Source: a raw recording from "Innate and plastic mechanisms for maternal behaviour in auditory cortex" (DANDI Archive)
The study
Pups away from the nest emit ultrasonic distress calls, and virgin females can learn to retrieve them while co-housed with a mother and litter. The authors imaged excitatory or inhibitory neurons in the auditory cortex of female mice during tones, recorded pup calls and altered calls, to ask how much of the cortical sensitivity to calls is innate and how pup experience and oxytocin affect it.

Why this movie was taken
It is one of many recordings across mice and sound sets, not chosen for what it shows, so it may be uneventful. Mouse EV27 (C57BL/6) is a pup-experienced, co-housed virgin; left auditory cortex, in vivo. Two-photon imaging of a calcium indicator (type not recorded) in excitatory neurons; a cell brightens as calcium rises with firing. Pitch-shifted versions of a pup call were played; the session label suggests call 71b shifted by 6, 3 and 9 semitones (our reading). Sound times are not stored, so no change can be tied to a sound. One grey panel, 232 frames, about 0.26 s apart, 0 to 59.14 s, from raw frames 274-507 of 980. Running mean of 3 frames (0.8 s), slight smoothing, fixed contrast, gamma 0.7, enlarged 1.5-fold; no motion or bleaching correction. Scale not recorded; the picture may be rotated or mirrored.

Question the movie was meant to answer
Do excitatory neurons in the auditory cortex of an experienced female change their calcium signal while pitch-shifted pup calls are played, and if so which cells, when and for how long?

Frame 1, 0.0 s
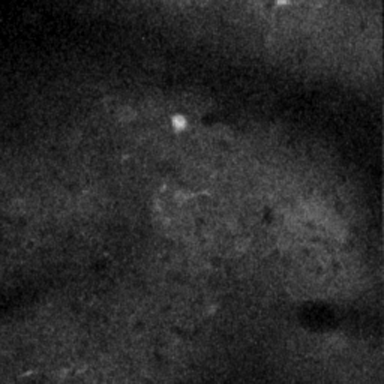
This is a patch of auditory cortex in a living, pup-experienced female, where excitatory neurons carry a calcium indicator. These cells receive sound-driven input from the auditory thalamus and from one another, while local inhibitory cells, not meant to be labelled here, restrain them. When a neuron spikes, voltage-gated channels admit calcium, the indicator brightens, and the signal outlasts the spikes as calcium is pumped out. The experiment asks whether neurons that may respond to pup calls still respond when the pitch is shifted, and so how broadly the experienced cortex treats a sound as a pup.

At the start most of the population sits near a low resting signal: a few somata are barely distinguishable from the diffuse neuropil, the mesh of labelled dendrites and axons. One compact soma stands far above the rest. It may be firing, but its brightness fills the whole cell body with no dim nucleus, so it may equally be an overfilled or unhealthy cell with permanently high signal; only its time course can tell. A thin process, probably a dendrite, runs from a faint cell body nearby. The broad dark bands are probably shadows of surface blood vessels, and the dark oval probably a vessel in cross-section, so cells there would be hard to read.

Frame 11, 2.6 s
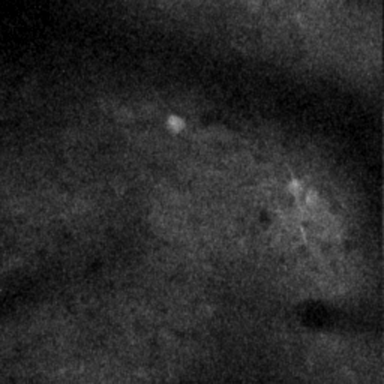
Two neighbouring excitatory neurons, between the small dark gap and the edge of the vessel shadow, now stand out from the neuropil, but firing is not the only explanation. One soma begins to emerge by about 1.3 s. The second follows at about 2.0 s and becomes the brighter by 2.6 s, with a thin process above it and another stretch below, probably dendrites. Spiking could do this if calcium entered soma and dendrites together, and staggered onsets would fit separate firing in the two cells.

The tissue is also moving through the focal plane, however. The whole field slips sideways slightly, the earlier dendrite and the fine processes at the field's edge vanish, and the bright soma becomes wider and dimmer, as if cut at another depth. The new cells may therefore have come partly into focus, and the bright soma's dimming is not clear evidence of falling calcium. A rise and decay at a steady focus would favour activity.

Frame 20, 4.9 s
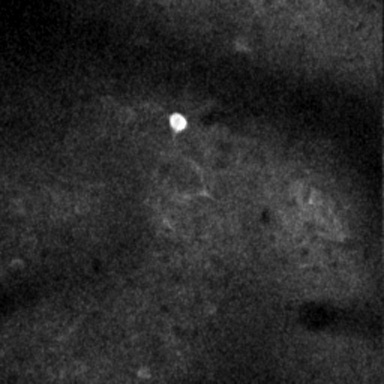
The compact neuron is probably firing a burst. Its soma stays dim until about 3.6 s, creeps up to 4.4 s, then roughly doubles to near the top of the display range by 4.9 s. Over the same second a stub fills from its lower pole and thin branches appear just beyond it, as expected if spikes load soma and dendrites together. The tissue has settled since about 3.5 s: vessel shadows and small dark holes hold their place and sharpness through the climb, so a shared shift in focus is a poor explanation, although a slight depth change cannot be excluded. A darker centre at 4.1 s hints at a nucleus excluding indicator, which weakens the earlier suggestion of an overfilled cell.

The two neighbouring neurons lose their sharp processes by 3.1 s while the tissue is still slipping, so depth may account for that. Their cell bodies then fade unevenly through the steady stretch to 4.9 s, and the brighter one does so smoothly, which fits calcium clearance. Faint bodies far apart, including one beyond the vessel shadow, brighten as the compact neuron does, so some shared drive is possible.

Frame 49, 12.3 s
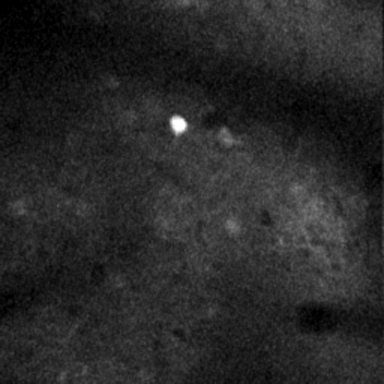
A neuron beside the small dark gap almost certainly fires. It is indistinguishable at 7.4 s, stands out with a fan of dendrites at 8.7 s, peaks near 9.2 s, then fades while staying in place. Its dendrites thin by 9.7 s and are gone by 12.3 s, when the soma is still faintly visible. A burst of spikes would do this: calcium enters quickly, then is pumped out, usually faster from thin dendrites than from the bulky soma. Other processes, right of the gap and near the compact neuron, light up at 8.7 s too, but the vessel shadows and dark holes neither move nor blur, so active dendrites explain them better than a change of depth.

A second cell, at the vessel-shadow edge near the compact soma, appears at 11.0 s and is still bright at 12.3 s, so these two do not switch on together.

The compact soma reaches the display limit by about 5.1 s and stays there until about 8 s. It then eases, with less of it saturated by 10 s, and lifts briefly again near 11.5 s. A long burst followed by clearance, with a little renewed firing, fits this better than a permanently high signal.

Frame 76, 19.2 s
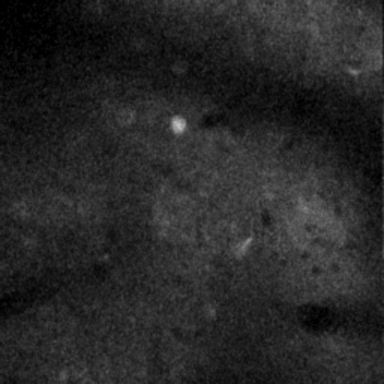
The compact neuron is clearing calcium: its soma falls steadily from the display limit at 12.3 s to well below it by 19.2 s, keeping its place and nearly its size. Calcium being pumped out after prolonged firing would do this, and so slow a fall suggests spiking that tapers rather than stops. That argues against the permanently high signal considered earlier. The tissue jolts briefly near 12.8 s but its landmarks are otherwise steady, so drift is unlikely to cause a seven-second decline. The cell's stub fades as well.

The cell at the vessel-shadow edge fades by about 15.9 s, so the two decays overlap but differ in length. A ring-shaped soma in the shadow above the compact neuron brightens from about 14 to 16.4 s as the compact cell falls, so the two are on separate schedules.

Elsewhere, short process segments light up one after another. A small spot flares in place near 14.6 to 15.1 s and fades, a branched piece stands out at 16.9 s and is faint a second later, and a rod near the dark gap flares at 18.4 s and is still bright at 19.2 s. With landmarks steady, these are probably dendrites of active neurons whose bodies lie outside the plane.

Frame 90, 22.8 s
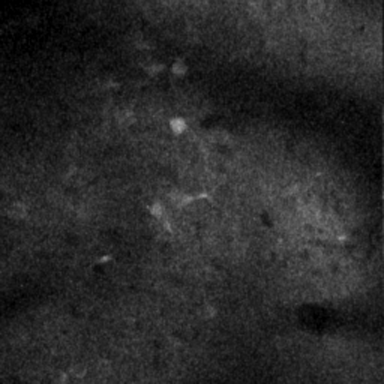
A pyramidal-shaped excitatory neuron left of centre has fired. Its soma and a tapering process, probably its apical dendrite, are absent at 19.7 s but stand out by 20.5 s, while the vessel shadows and compact soma keep their places. The process fades by about 21.5 s and the soma dims more slowly, as expected if calcium clears sooner from a thin dendrite. The rod near the dark gap fades over the same period, so its cell is on a separate time course, and the small spot seen earlier flares again near 22 s in the same place.

By 22.8 s several more structures join in. A process beside this neuron, faint at 22.3 s, brightens, another stretch appears below its soma, and two somata in the vessel shadow and a thin fibre near the compact cell emerge together. The dark landmarks stay put and sharp, so a depth shift large enough to bring in such scattered structures is unlikely; shared or closely timed synaptic drive is the better guess.

The compact soma dims only a little further and remains well above the neuropil, so its earlier steady decline has slowed; continued low-rate firing or a high resting signal could hold it there.

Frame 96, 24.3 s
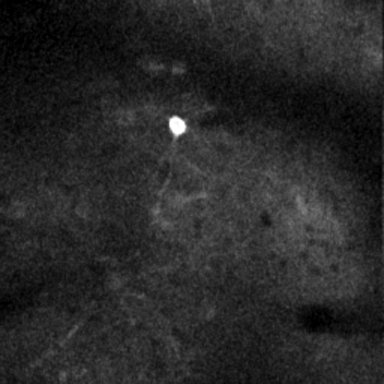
The compact neuron fires a second burst. Its soma is steady until about 23.3 s, begins to climb by 23.6 s and is at the display limit by 24.3 s, more than doubling within a second. A thin dendrite becomes traceable from its lower side toward the pyramidal-shaped neuron, and a second arm starts to fork from it. The stub and nearby branches also lit up during this cell's first rise near 4.9 s, as expected if spikes load soma and dendrites together each time. A darker centre at 24.1 s, as the soma fills, hints again at a nucleus low in indicator.

The dark landmarks keep their place and sharpness throughout, so a shift in depth is a poor explanation for so large a rise. This also supports reading the slow decline to 19.2 s as calcium clearance.

Other elements follow their own courses. An oblique fibre lights up far away in the lower left, as do others near the top edge, while the pyramidal-shaped cell goes on fading from its own burst and the branched process beside it dims. Active dendrites or axons explain these best. One soma in the vessel shadow flattens slightly, so a small change of cut may still contribute there.

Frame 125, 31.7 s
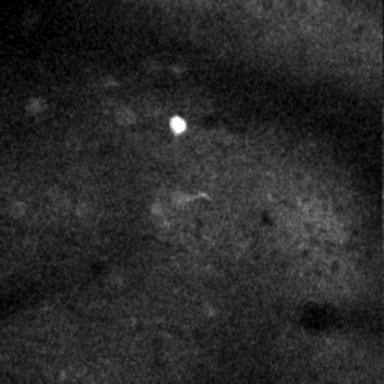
Excitatory neurons in several places brighten one after another, as sparse, staggered firing would produce. A cell body and its processes beyond the upper vessel shadow stand out at 25.6 and 26.9 s and are mostly gone by 28.2 s. By then a cell in the shadow left of the compact neuron has appeared, and it fades through 31.7 s. A round cell far to the left follows at 30.5 s. The tissue is at its steadiest here, so focus has little part in these.

The pyramidal-shaped neuron brightens again from about 27 s, holds at an intermediate level, and is strongest near 30.2 to 30.5 s, when forked processes below it, probably basal dendrites, join in. By 31.7 s they have faded and the soma is dimmer, as in its earlier episode. Two bursts about 2.5 s apart would explain the stepped rise. The branched process beside it brightens with the second step, so shared drive is possible.

The compact soma is still at the display limit in its brightest part, but the saturated area shrinks to less than half between 26.6 and 29.7 s and then grows a little by 31 s. Its dendrite is gone by 28.2 s, ahead of the soma. Calcium clearance with a little renewed firing fits this.

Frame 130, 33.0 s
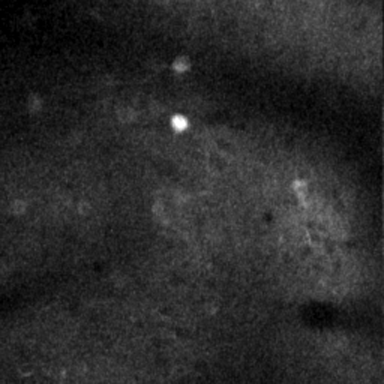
Two excitatory neurons far apart brighten on different schedules, which fits separate firing, though the plane is also starting to shift. The cell in the vessel shadow above the compact neuron is faint at 31.7 s and climbs steadily to more than three times that signal by 33.0 s. Its rise is under way before the tissue moves. The other, between the small dark gap and the shadow's edge, rises later and faster: it is barely hinted at by 32.5 s and stands out with a tapering process, probably a dendrite, by 33.0 s. Calcium entering soma and dendrite together during a burst would produce that, but the tissue slips sideways over the same half second, so depth may share in it.

Fine processes emerge below the compact neuron and near the far upper edge from about 32.3 s, and the pyramidal-shaped cell turns ring-like, as if cut through its indicator-poor nucleus. The branched process beside it fades at the same time, through falling calcium, drift or both.

The compact soma shows less saturated area by 33.0 s, so its calcium is probably easing again after the long second burst.

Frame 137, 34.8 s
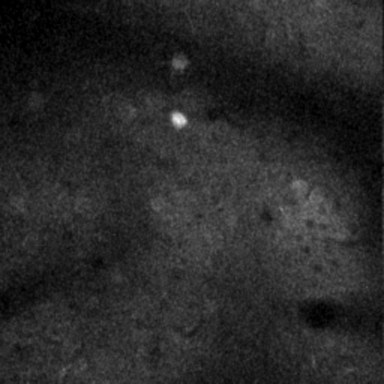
The focal plane has probably moved to a different level of the cortex, so most of this interval's fading cannot be read as falling calcium. The neuron between the small dark gap and the vessel shadow loses its tapering process by about 33.8 s. By 34.8 s a broader, dimmer soma lies there, with a faint ring-shaped cell beside it. Calcium clearance could dim a dendrite this quickly, but fibres below the compact neuron vanish in the same second, a different short fibre appears beside the dark gap from 34.3 s, and small dark holes, perhaps unlabelled cell bodies, nuclei or capillaries, sharpen in the neuropil. This weakens my case at 33.0 s for a burst in that neuron.

The compact soma goes from round to obliquely oval and less saturated, as if cut differently, so its easing is not clearly neural. The cell in the vessel shadow dims more gradually, which could include calcium decay, but the cells far to the left fade too.

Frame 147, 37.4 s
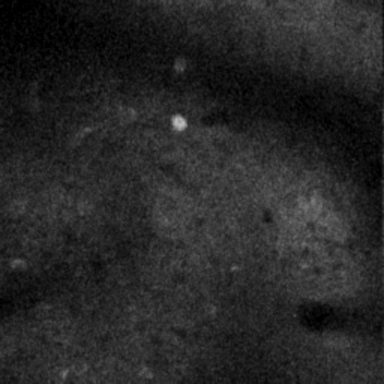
The excitatory neurons are mostly being cut at changing depths, and one shows this well. The faint ring-shaped cell by the vessel shadow becomes a crisp ring at 35.3 s, with indicator in its cytoplasm and little in its nucleus. By 36.1 to 36.6 s it is a filled, tapering body, and by 37.4 s it has nearly merged with the neuropil. Rising calcium could brighten the ring, but closing its centre fits a plane leaving the nucleus for the cell's edge. Its broader neighbour fades by about 36.1 s, while short processes nearby appear around 36.1 s and are mostly gone by 37.4 s, when a curved fibre emerges far to the left.

The cell in the vessel shadow dims gradually throughout, so it remains the better candidate for calcium clearance, though drift could contribute. The compact soma becomes round again, dims early, then holds below the display limit. It shows a slightly darker centre at 37.4 s, and a cell that has twice brightened steeply and faded slowly is unlikely to be merely overfilled.

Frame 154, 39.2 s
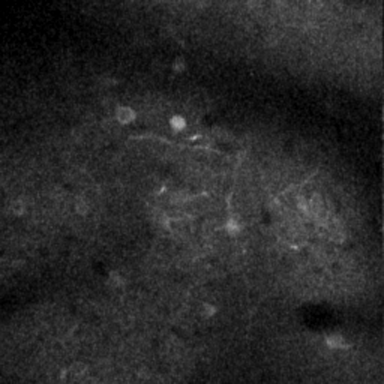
Several excitatory neurons and dendrites are probably active in quick succession as the tissue comes back to rest. By 38 s the landmarks are almost back in their usual place and sharp again, so the bright arrivals are not explained by a sweep into another level. A short process near the pyramidal-shaped neuron appears at 37.6 s and fades after 38.4 s; it lies where a branched piece flared at 16.9 s. Another, below the compact neuron, stands out at 38.4 s and is dimmer by 39.2 s, when a long thin fibre, dendrite or axon, runs beneath it. A cell beyond the oval vessel brightens early in the interval. A ring-shaped cell left of the compact neuron stands out from 38.4 s, as the curved fibre far to the left disappears.

The neuron just left of the small dark gap is the best candidate for firing: its soma is faint at 37.9 s and grows through 38.9 s, along with an ascending process, probably its apical dendrite. The soma matches the one that flared at 8.7 s in the same place, which makes a second burst likely. Residual depth change may still contribute, because the last of the tissue's return overlaps the first arrivals.

The compact soma dims slightly, so the field is not brightening uniformly.

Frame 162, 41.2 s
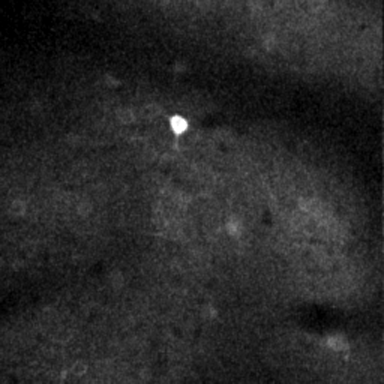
The compact neuron fires a third burst. Its soma dips slightly at 39.9 s, starts climbing by 40.2 s and reaches the display limit by 41.0 s, with a process, probably a dendrite, clear below it at 41.2 s. The signal more than doubles in under a second, as in its two earlier rises. The tissue jolts sideways just before, near 40 s, but it has settled by 40.7 s while the soma stays bright, so focus cannot account for the rise.

A patchy, darker centre at 40.5 s hints at a nucleus. Three steep rises from a lower baseline make an overfilled or dying cell unlikely.

The neuron beside the dark gap probably fires again as well: its soma dips after 39.2 s and recovers by 40.5 to 40.7 s, and its ascending process and nearby branches partly return with it before fading by 41.2 s. Dendrites loaded with calcium by a second, smaller burst would do this, although the jolt may have exaggerated the dip. The ring-shaped cell left of the compact neuron stays faint, having dimmed since 39.2 s, so its brief rise has passed.

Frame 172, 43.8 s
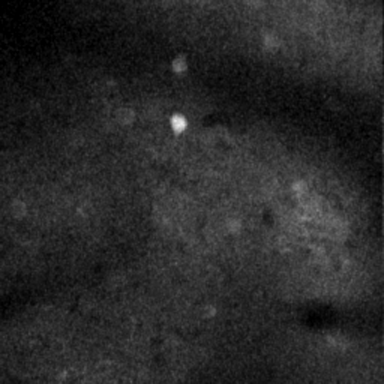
The compact neuron is clearing calcium after its third burst. Its process is faint by 42.0 s and gone by 43.8 s, while the soma stays put and eases below the display limit from about 42.5 s. A thin dendrite usually loses calcium faster than a soma, so this order fits. The fall is smooth and the tissue steady until about 43.5 s. It is quicker than the decline to 19.2 s, so firing probably stopped more abruptly.

The neuron above it in the vessel shadow does the opposite, emerging by 41.7 s and holding through 43.8 s. Separate firing explains this better than two cells lying at different depths, because this neuron also brightened near 23 s just as the compact soma began to rise. A cell beyond the upper vessel shadow brightens from about 41 s, peaks near 42.5 s and remains visible, so a third neuron is probably active.

The neurons beside the dark gap fade gradually from their own earlier rise. The neuron by the vessel shadow begins to brighten from 43.0 s. Processes right of the gap sharpen around 43.3 s, then blur as the landmarks soften at 43.8 s, so focus is starting to matter again only at the end of the interval.

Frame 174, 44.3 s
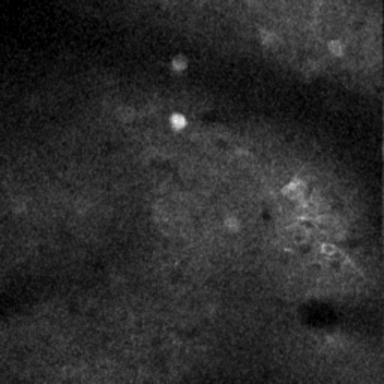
The focal plane has probably shifted again, cutting the excitatory neurons right of the small dark gap through their middles. By 44.0 s one appears as a ring, with indicator in its cytoplasm and little in its nucleus, and by 44.3 s a thin process, probably a dendrite, extends away from it. The neuron by the vessel shadow widens and gains a fine process, and branches sharpen between the two. Shared synaptic drive could raise calcium in this cluster, but it would not easily outline the dark holes that sharpen among the cells, probably nuclei or unlabelled cell bodies. Similar holes and a broad soma appeared here at 34.8 s, so the plane may be revisiting that level.

A cell beyond the upper vessel shadow emerges too, while the ring cell turned disc left of the compact neuron and the cells far to the left and below fade, as expected if focus changed. The compact soma goes from tapered to round but stays bright, so this says little about its calcium.

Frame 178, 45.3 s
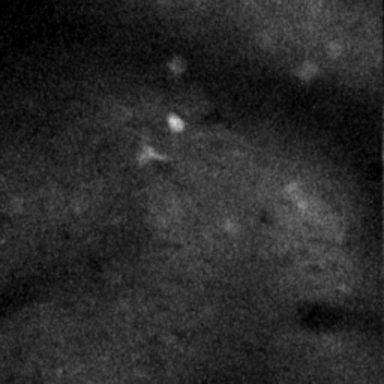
The focal plane has probably left the level reached at 44.3 s, so the collapse of the cluster right of the small dark gap is not mainly calcium clearance. The ring-shaped cell and its dendrite persist to 44.5 s, fade at 44.8 s and are gone by 45.1 s, while the neuron by the vessel shadow loses its fine process and blurs. Most of the dark holes among them fade too. Falling calcium alone would not erase those, and the tissue also slips slightly sideways.

Against this fading, an excitatory neuron just below and left of the compact cell brightens steadily from 44.5 s, with a tapering process, probably a dendrite. It lies well above the pyramidal-shaped neuron's site and has not stood out before, so it is a new cell. A burst could load both soma and dendrite with calcium, but a broad soma also emerges at the far edge of the upper vessel shadow as its neighbours fade, so with the tissue moving a depth change explains both arrivals about as well.

The compact soma turns from round to oval and dims slightly, as at 34.8 s, probably because it is cut differently.

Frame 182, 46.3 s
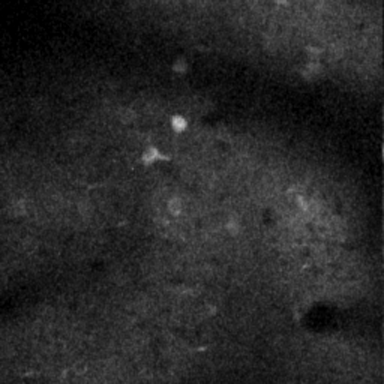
The focal plane has probably moved again as the tissue slips back toward rest, cutting the excitatory neurons at a new level, so most arrivals here need not mean firing. A ring-shaped cell well below the compact neuron emerges from 45.6 s and is clear by 46.1 s, its indicator-poor nucleus visible. Short fibres appear across the lower tissue from 45.8 s, and a thin process beside the oval vessel shows at 46.1 s, then fades. Meanwhile the vessel's outline becomes rounder and the broad soma at the far edge of the upper vessel shadow breaks into smaller patches. Synaptic drive would not reshape a vessel.

The neuron below and left of the compact cell is the exception. It goes on brightening to about 46.1 s, reaching roughly three times the signal it had before 44 s, with its tapering process, and its soma turns ring-like by 46.3 s. A gain that continues while the tissue returns to its usual place is better explained by rising calcium than by sharper focus, although the new cut probably helps reveal the nucleus. The darker centre argues against overfilling.

The compact soma rounds up again from 45.8 s without brightening, which again points to a different cut.

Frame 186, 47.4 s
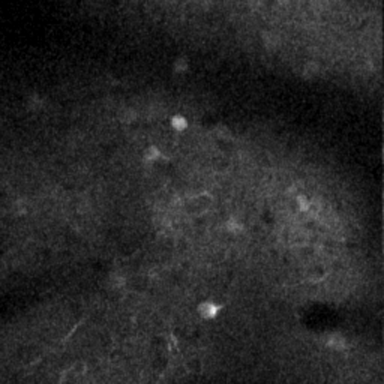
An excitatory neuron to the left of the oval vessel has fired. It has been a faint spot all along, is barely brighter at 46.9 s, then climbs steeply to near the display limit by 47.4 s, with a short process, probably a dendrite. A burst could load soma and dendrite this quickly, and no other new arrival becomes nearly as bright. Its visible cross-section widens as it brightens, but the resting spot lies at the pole where the process leaves, and the rest of the soma fills in beside it. Calcium lifting a dim, already present cell body above the neuropil would look like this without any change of depth. The dimmer side may contain the nucleus. A later fall with its shape unchanged would confirm firing.

The landmarks are nearly back in place by now, so depth plays a smaller part than at 44 to 46 s. The ring-shaped cell below the compact neuron fades by 46.9 s as the last of that shift passes, and fibres emerge in the lower tissue and above the vessel from 47.1 s. The neuron below and left of the compact cell dims gradually and smoothly, as calcium clearance would produce. The compact soma barely changes.

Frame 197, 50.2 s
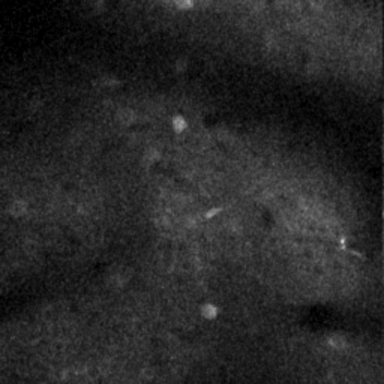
The neuron left of the oval vessel passes the test set at 47.4 s, so firing is now the convincing explanation. It peaks at about 47.6 to 47.9 s, then declines smoothly through 50.2 s, losing half of its rise in about 2 s, while its soma keeps its place and much the same round outline. Its process shortens by 48.6 s and is gone by 49.7 s, and the bright zone at its base evens out into a dimmer disc. Calcium pumped out of a thin dendrite sooner than from the bulky soma would produce this order after a burst.

The neuron below the compact cell fades over about the same time, smoothly rather than abruptly, so it too is probably clearing calcium from its rise at 44 to 46 s. Fibres in the lower tissue are lost by 48.4 s and the neuron by the vessel shadow by about 49.7 s; the tissue slips and blurs briefly near 49.5 s, so depth may contribute to that last loss.

By 50.2 s a rod near the dark gap, two bright spots with a thin process at the shadow's edge, and a soma beyond the upper shadow emerge together. They are probably active dendrites and a cell, although the slip just before makes a depth change possible. The compact soma only elongates and dims slightly.

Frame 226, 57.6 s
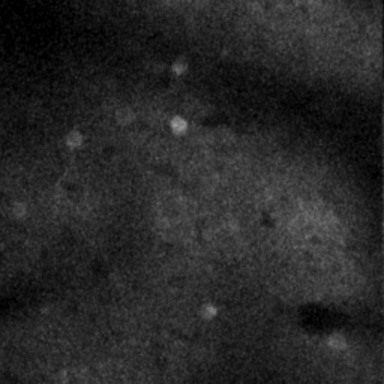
The neuron left of the oval vessel almost certainly fires again. Its soma keeps fading to a dim disc by 52.7 s, then reaches the display limit by 53.8 s, with the short process, probably a dendrite, back on the same side. It then declines through 55.0 and 56.3 s to near its earlier dim level by 57.6 s, in place and with much the same outline. A fast rise and slower fall fit a burst of spikes followed by calcium clearance. While it flares, the compact soma and the cell left of the dark gap barely change, so a depth shift or field-wide activation is a poor explanation. The two peaks lie about 6 s apart, but neither can be tied to a call.

The neuron left of the dark gap has probably had another burst of its own: its soma and nearby processes brighten together at about 51.5 s, the processes are mostly gone by 52.7 s, and the soma fades over several seconds, as it did after 8.7 s. Landmarks hold still meanwhile.

The cell above the compact neuron brightens again from about 56.5 s, and another far to its left, with a thin process, emerges by 57.6 s. Both look like new firing, though the tissue jolts briefly near 57.5 s.

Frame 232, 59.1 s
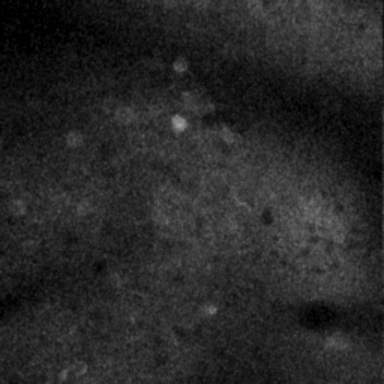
The last second and a half shows mainly calcium clearance, seen through tissue that has just steadied after a brief jolt near 57.5 s. The neuron left of the oval vessel keeps fading and shrinks from a disc to a small spot by about 58.6 s. That is how it looked at rest for the first 46 s of the movie, so it is probably dropping back toward its resting calcium rather than leaving the plane.

The cell far to the left loses its thin process by about 58.1 s and its soma then dims, the order expected for clearance after firing. Dark holes sharpen near the gap by 58.6 s because the jolt is over. Looped processes emerge at the lower edge, and faint patches appear beside the compact neuron by 58.9 s, through weak activity or a slightly different cut. The cell above the compact neuron stays bright and turns ring-like, its nucleus now distinguishable.

The compact soma stays at its low baseline, still brighter than any neighbour but only about a third of its burst level. Overall, several excitatory neurons, the compact one included, fired repeatedly and mostly at different times; whether calls drove any of them cannot be told.

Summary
Excitatory neurons in auditory cortex integrate thalamic and local input. Spikes admit calcium, which brightens the indicator until the calcium is cleared. Here scattered neurons and dendrites brightened quickly and faded more slowly, mostly at different times, as sparse, staggered firing would produce. The compact neuron fired three strong bursts, rising at 4.4–5.1, 23.6–24.6 and 40.2–41.0 s from a low baseline to the display limit, then decaying over several seconds; dendrites from its lower pole filled each time. The neuron beside the small dark gap fired near 9, 39–41 and 51.5 s, the pyramidal-shaped neuron near 20.7, 27.6 and 30.2 s, and the neuron left of the oval vessel at 47.6 and 54.0 s. The cell above the compact neuron rose near 23, 33, 42–43 and 57 s. Real tissue shifts, at 0–3, 33–37 and 44–46 s, explain some ring-shaped and short-lived appearances then, and brief jolts occur near 12.8, 40, 49.5, 55.3 and 57.5 s. Between these, landmarks held still and focus explains little.

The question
The movie answers the first part well: excitatory neurons in this experienced female do change their calcium signal while the pitch-shifted calls are played. About ten cell bodies show clear transients, most rising within about a second. Falls to half take roughly one to four seconds in most cells and up to eight or more in the compact neuron. The best frames are 4.9, 24.3 and 41.0 s (compact neuron), 8.7 s (cell beside the gap), 20.5 and 30.5 s (pyramidal-shaped), 46.3 s (cell below and left of the compact neuron), and 47.9 and 53.8 s (left of the oval vessel). Cells active during the tissue shifts, notably the cluster right of the gap at 44.3 s, are less certain. Without sound times, and with no unshifted call for comparison, the movie cannot show whether calls drove any change or whether pitch mattered.

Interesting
1. The compact soma looked like an overfilled or unhealthy cell, but it behaves as a healthy, strongly active one: it returned to a baseline about a third of its peak, and its darker nucleus showed as each burst began. Another recording of this field, with different calls (rec_15980524), shows it and the pyramidal-shaped neuron rising and decaying repeatedly. I am confident it fires, not of what drives it; sound times would test that.

2. Single dendrite segments flared repeatedly in place: one piece near the pyramidal-shaped neuron at 16.6, 25.1, 28.4 and 38.1 s, and a spot at 15.1 and 22.0 s. Some flares were alone and some came with a nearby soma. They could be branches of neurons below the plane or local dendritic events. I cannot choose; fast multi-plane imaging with a structural marker would.

3. The branched process beside the pyramidal-shaped neuron brightened near 5, 13, 23, 31, 39 and 48 s, about 7 to 10 s apart, with an extra flare near 51 s. A repeating sound could pace it, but so could chance among many processes, and my confidence is low. Aligning it to the sound times would settle this.

